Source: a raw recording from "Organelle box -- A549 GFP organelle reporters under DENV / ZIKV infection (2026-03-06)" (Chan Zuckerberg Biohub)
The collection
Live A549 human lung adenocarcinoma cells, each well carrying one GFP-tagged organelle marker (MAP4, TOMM70, VPS35, ATG101, ATP1B3 or PEX3), were imaged in 3D on a spinning-disk confocal under Dengue infection, Zika infection or no infection (two control wells). For ATG101 there are 8 Zika fields (well D4), 9 Dengue fields (C4) and 17 uninfected fields (A4, B4). Fields of one well may overlap and are not independent replicates.

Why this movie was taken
It is one Zika field from well D4, not chosen for what it shows. Left panel: GFP-ATG101, a marker for autophagosome formation sites, as a maximum projection that may not span the full cell depth; gamma 0.7, fixed contrast, brightest parts can saturate. Right panel: label-free phase, one plane, same field. 0.353 µm per pixel. Only 4 frames, at 0, 6, 12 and 18 h after the first; filming began a few hours after virus was added, dose not given. No channel reports which cells are infected. Cells can move, divide or detach unseen between frames. Bleaching, drift and focus are uncorrected.

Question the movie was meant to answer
Do the distribution and brightness of GFP-ATG101, and the shape and number of the cells, change over 18 h in a Zika-exposed well, and does any change differ from that in uninfected or Dengue wells?

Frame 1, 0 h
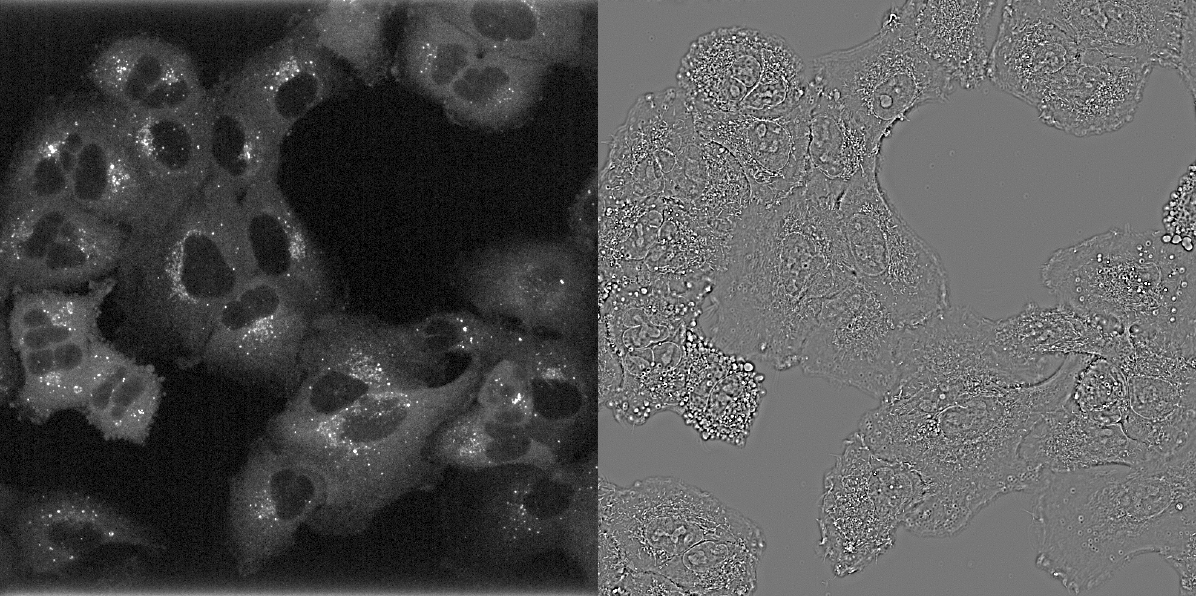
These A549 lung epithelial cells carry GFP-tagged ATG101, a subunit of the ULK1 autophagy-initiation complex, in which it binds and stabilises ATG13 (PMC3330011). From other work, active mTORC1 holds this complex dispersed in the cytosol; when mTORC1 activity falls, the complex gathers at ER-associated sites where autophagosomes begin. Zika replicates on remodelled ER. In fetal neural stem cells its NS4A and NS4B suppress Akt–mTOR signalling and raise autophagy, but another study in neuronal and glial cells found the opposite, mTORC1 activated and autophagy suppressed (both reviewed in PMC8538649). The direction to expect in lung cells is therefore open, and this well asks whether ATG101 redistributes as infection proceeds.

At this first time point, a few hours after virus addition, most cells hold ATG101 both as a diffuse cytoplasmic pool, largely excluded from the nuclei, and as puncta. The puncta crowd against one side of many nuclei, probably where ER, Golgi and lysosomes concentrate; some may be lysosomal or autofluorescent rather than initiation sites. Most cells are flat and spread in contiguous islands beside open substrate, and several have lobed or multiple nuclei. One small group at left looks stressed: its cells have knobbly edges and refractile vesicles or blebs in phase, a diffuse pool about twice as bright as in flat neighbours, and fewer, coarser ATG101 bodies, some ring-like. Their compact shape could itself brighten the projection. Similarly blebbed cells are present in uninfected wells at the same time, so this look is not a sign of virus. Nothing identifies infected cells, and puncta alone cannot separate new initiation from stalled turnover.

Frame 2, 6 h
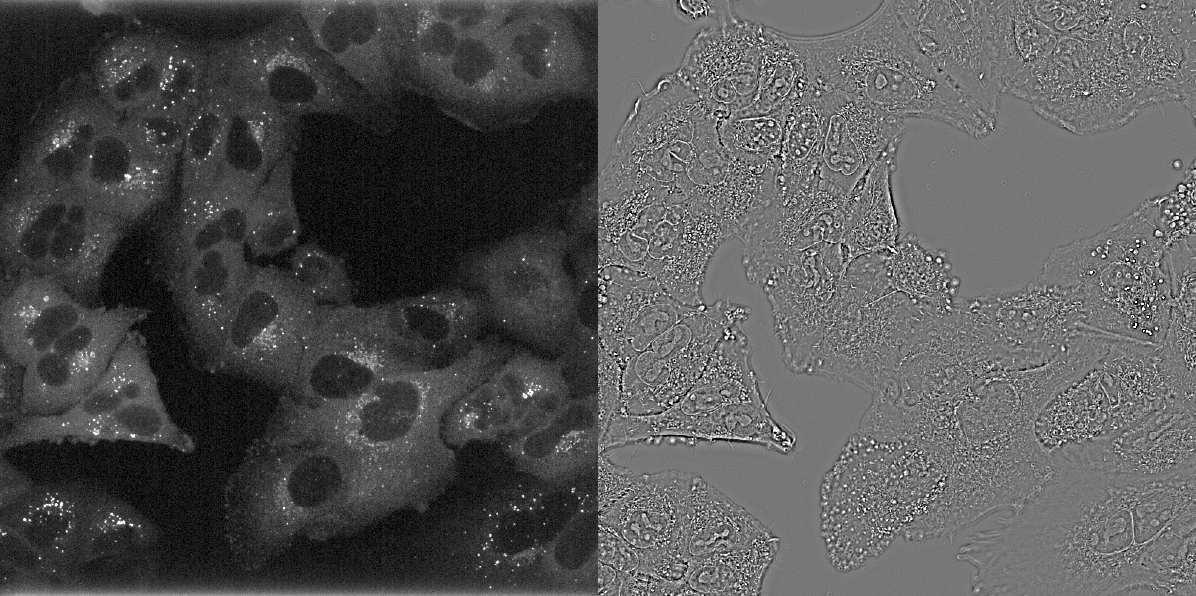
The cells stay alive and motile, with no field-wide shift of ATG101 from the diffuse pool into puncta. The group I called stressed has largely recovered its shape: its cells have spread, lost most of their refractile vesicles and stretched a smoother, concave edge between anchored corners, probably under actomyosin tension. That weakens my reading of early virus damage. They still hold a brighter diffuse pool and some ring-like ATG101 bodies after flattening, so compactness alone does not explain the brightness; higher reporter expression might.

Elsewhere the islands rearrange, opening a gap between the left-hand group and the central cells while others advance onto bare substrate. Puncta look coarser or more scattered in several cells, notably along the lower edge, yet remain fine and juxtanuclear in others. This could reflect uneven infection, ordinary cell-to-cell variation or focus. One lower central cell is now densely beaded in phase without a matching rise in ATG101 puncta, so surface or vesicle changes and ATG101 clustering need not go together.

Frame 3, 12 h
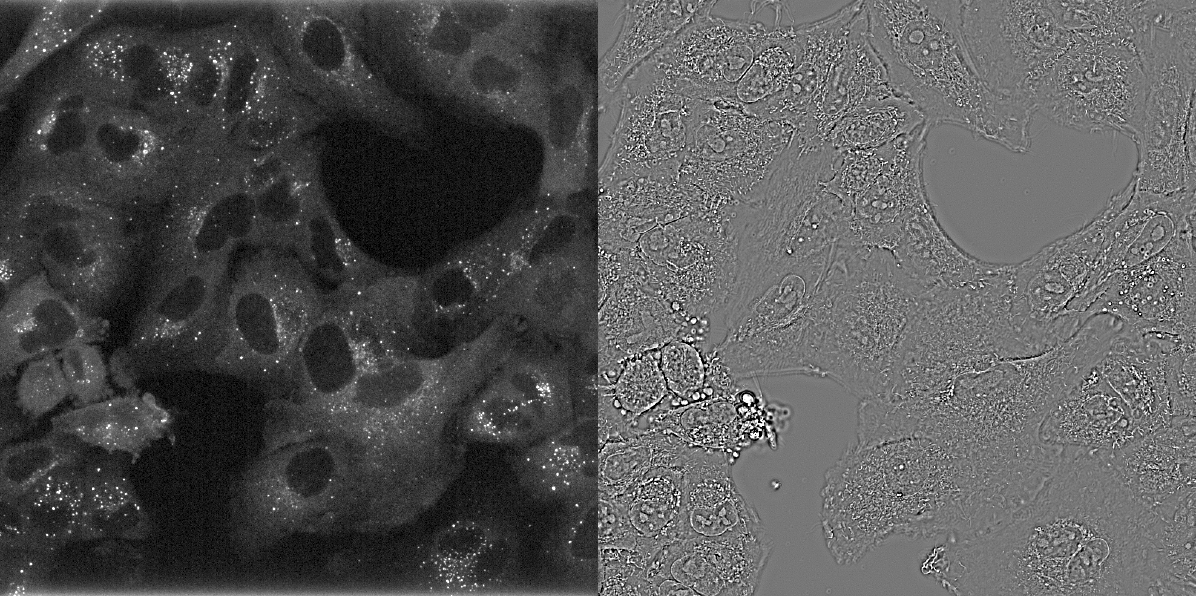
ATG101 puncta have become denser across much of the field while the diffuse pool holds its level: about 207 bright puncta per 10,000 µm² of cell, against 172 at 6 h and 150 at 0 h. The gain is clearest in the upper cells, where coarse puncta pack beside the nuclei, and at the lower edge; central cells keep mostly fine juxtanuclear ones. The puncta are no sharper than at 0 h, so better focus does not easily explain it. More frequent initiation, slower turnover of initiation sites, or GFP collecting in lysosomes would all look like this, and only some cells take part.

The brighter group at left has contracted again, so its recovery at 6 h was temporary. The cells have lost their stretched edge and anchored corner. Two are now small and rounded, possibly daughters of an unseen division, and a neighbour has a ragged edge beside a cluster of highly refractile blebs. Mitotic rounding could explain the pair; strong actomyosin contraction with weakening adhesion could explain the ragged cell, either as early death or as another reversible episode. ATG101 remains both diffuse and punctate there, and compaction probably adds to its brightness.

Most other cells look healthy. They have spread and moved to close much of the gap between the left and central islands, and the upper opening has shrunk to roughly 2,400 µm². The beaded lower central cell has flattened and lost most of its beading, so that state was reversible too. The local damage cannot be assigned to Zika.

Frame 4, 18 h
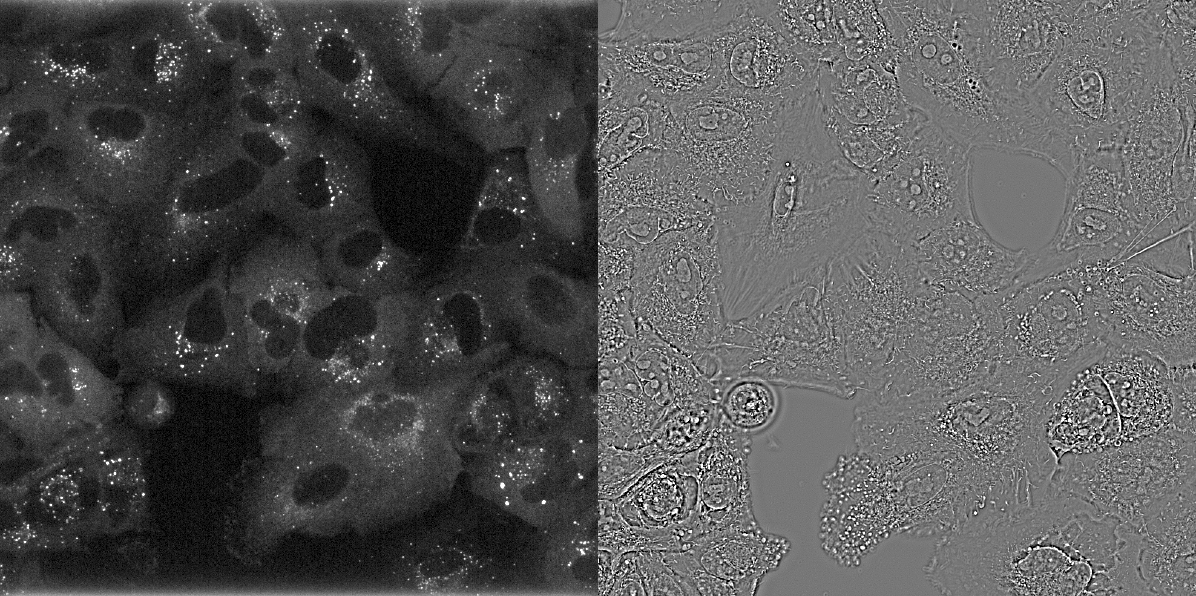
ATG101 puncta stay as dense across the field as at 12 h, about 196 per 10,000 µm² of cell, but the brightest are brighter, and they stand out beside the nucleus in several central cells that held fine ones before; the upper cells keep the coarse puncta they already had. In two central cells the puncta border a dimmer juxtanuclear zone, and one large nucleus is indented around it. From other work in glioma-derived cells, Zika gathers the ER into a ring-shaped compartment beside the nucleus that bends the nucleus into a bean shape, in 23% of infected cells at 12 h and 79% at 24 h, with centrosome and Golgi closely associated (PMC8699624). A normal Golgi–centrosome region could look the same, and lobed nuclei were present at 0 h and in uninfected wells. The added brightness could mean more initiation, slower turnover or slightly sharper focus. One lower central cell has only a fine perinuclear collar, so the response remains uneven.

The left-hand group has respread and lost its bleb cluster, weakening the early-death reading for most of it. One rounded cell sits at its edge, with a diffuse pool less than half as bright as the group's; it may be dividing or detaching, and need not have come from the group. At lower left, one cell's organelle-packed, punctate centre is now surrounded by clear spaces poor in ATG101, which could be large vacuoles, retraction or one cell engulfed by another. The lower central cell has beaded again along its free margin, and the pair at lower right, already joined along a seam, has become denser and more refractile with knobs at its edge. The upper opening has narrowed to about 1,000 µm², so most cells still spread and move, without widespread killing.

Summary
A549 cells hold ATG101 in a diffuse cytoplasmic pool and in puncta. From other work, ATG101 stabilises ATG13 in the ULK1 complex (PMC3330011), which gathers on ER-associated sites to start autophagosomes when mTORC1 activity falls. At 0 h most cells already had both forms, with puncta crowded beside the nucleus, so the reporter did not start from a puncta-free state. Bright puncta then became denser, from about 150 per 10,000 µm² of cell at 0 h to 172 at 6 h and 207 at 12 h, and held at 196 at 18 h. The rise was uneven: the lower edge changed first, upper cells were conspicuous by 12 h, several central cells by 18 h, and one lower central cell kept only a fine perinuclear collar.

Cell shape changed repeatedly. The brighter left-hand group was blebbed at 0 h, spread at 6 h, contracted with a bleb cluster at 12 h, and mostly respread at 18 h, with one rounded cell at its edge. At 18 h one lower-left cell had clear spaces around its organelle-packed centre. Elsewhere the islands spread, covering about 73% of the field at 0 h and 93% at 18 h, and narrowed the upper opening, so most cells remained adherent and motile.

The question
This movie answers the question partly. ATG101 puncta became about 30% denser over 18 h, nearly all of it by 12 h, without a field-wide loss of the diffuse pool; that pool fell slightly by 18 h, but bleaching, cell thinning and projection depth are uncontrolled and the brightest puncta saturate. Individual puncta did not grow measurably on average. Cell shape clearly changes, largely through spreading and reversible contraction. Migration, unseen divisions and multilobed nuclei prevent a firm count of cell gain or loss. Widespread death is not seen.

Against other wells measured the same way, puncta density rose in two further Zika fields (120 to 181 and 119 to 220), stayed nearly flat in one Dengue field (146 to 160) and one uninfected field (137 to 148), but rose in the other uninfected field (78 to 125). All three Zika fields ended higher than the controls, which hints at a Zika-well effect. It is not proof: the rise overlaps one control, each condition other than uninfected is a single well, fields may overlap, and infected cells are unmarked. Blebbing, lobed nuclei and spreading into open substrate also occur in uninfected wells, so they are not specific to Zika.

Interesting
1. The lower central cell is densely beaded at 6 h, flatter at 12 h and beaded again at 18 h, without a matching ATG101 change. This may be reversible surface blebbing or vesicle turnover. I am fairly sure of the change but less sure it is the same cell throughout. Similar beaded cells appear in uninfected wells, so virus need not be involved. Minute-scale imaging with a membrane dye and a ROCK inhibitor would test blebbing.

2. Puncta become denser in some cells and not their neighbours, and at 18 h some puncta border a dim zone beside an indented nucleus. Zika's ER compartment can bend nuclei this way (PMC8699624), and in liver cells Zika activates ULK1 through AMPK (PMC9667116), but a Golgi region, reporter expression or slower turnover would also fit. Confidence in any viral cause is low. Staining this field for viral NS3 or dsRNA, LC3, a lysosome marker and a Golgi marker, with bafilomycin to measure flux, would separate these.

3. The upper opening keeps a largely smooth, curved rim as it shrinks from about 2,400 µm² at 12 h to 1,000 µm² at 18 h, suggesting a contractile actomyosin cable alongside crawling; at 12 h one cell also pushes a pointed edge into it. Smooth concave rims occur in uninfected wells too. Confidence is low to moderate. Live F-actin imaging with myosin inhibition or laser cutting of the rim would test it.

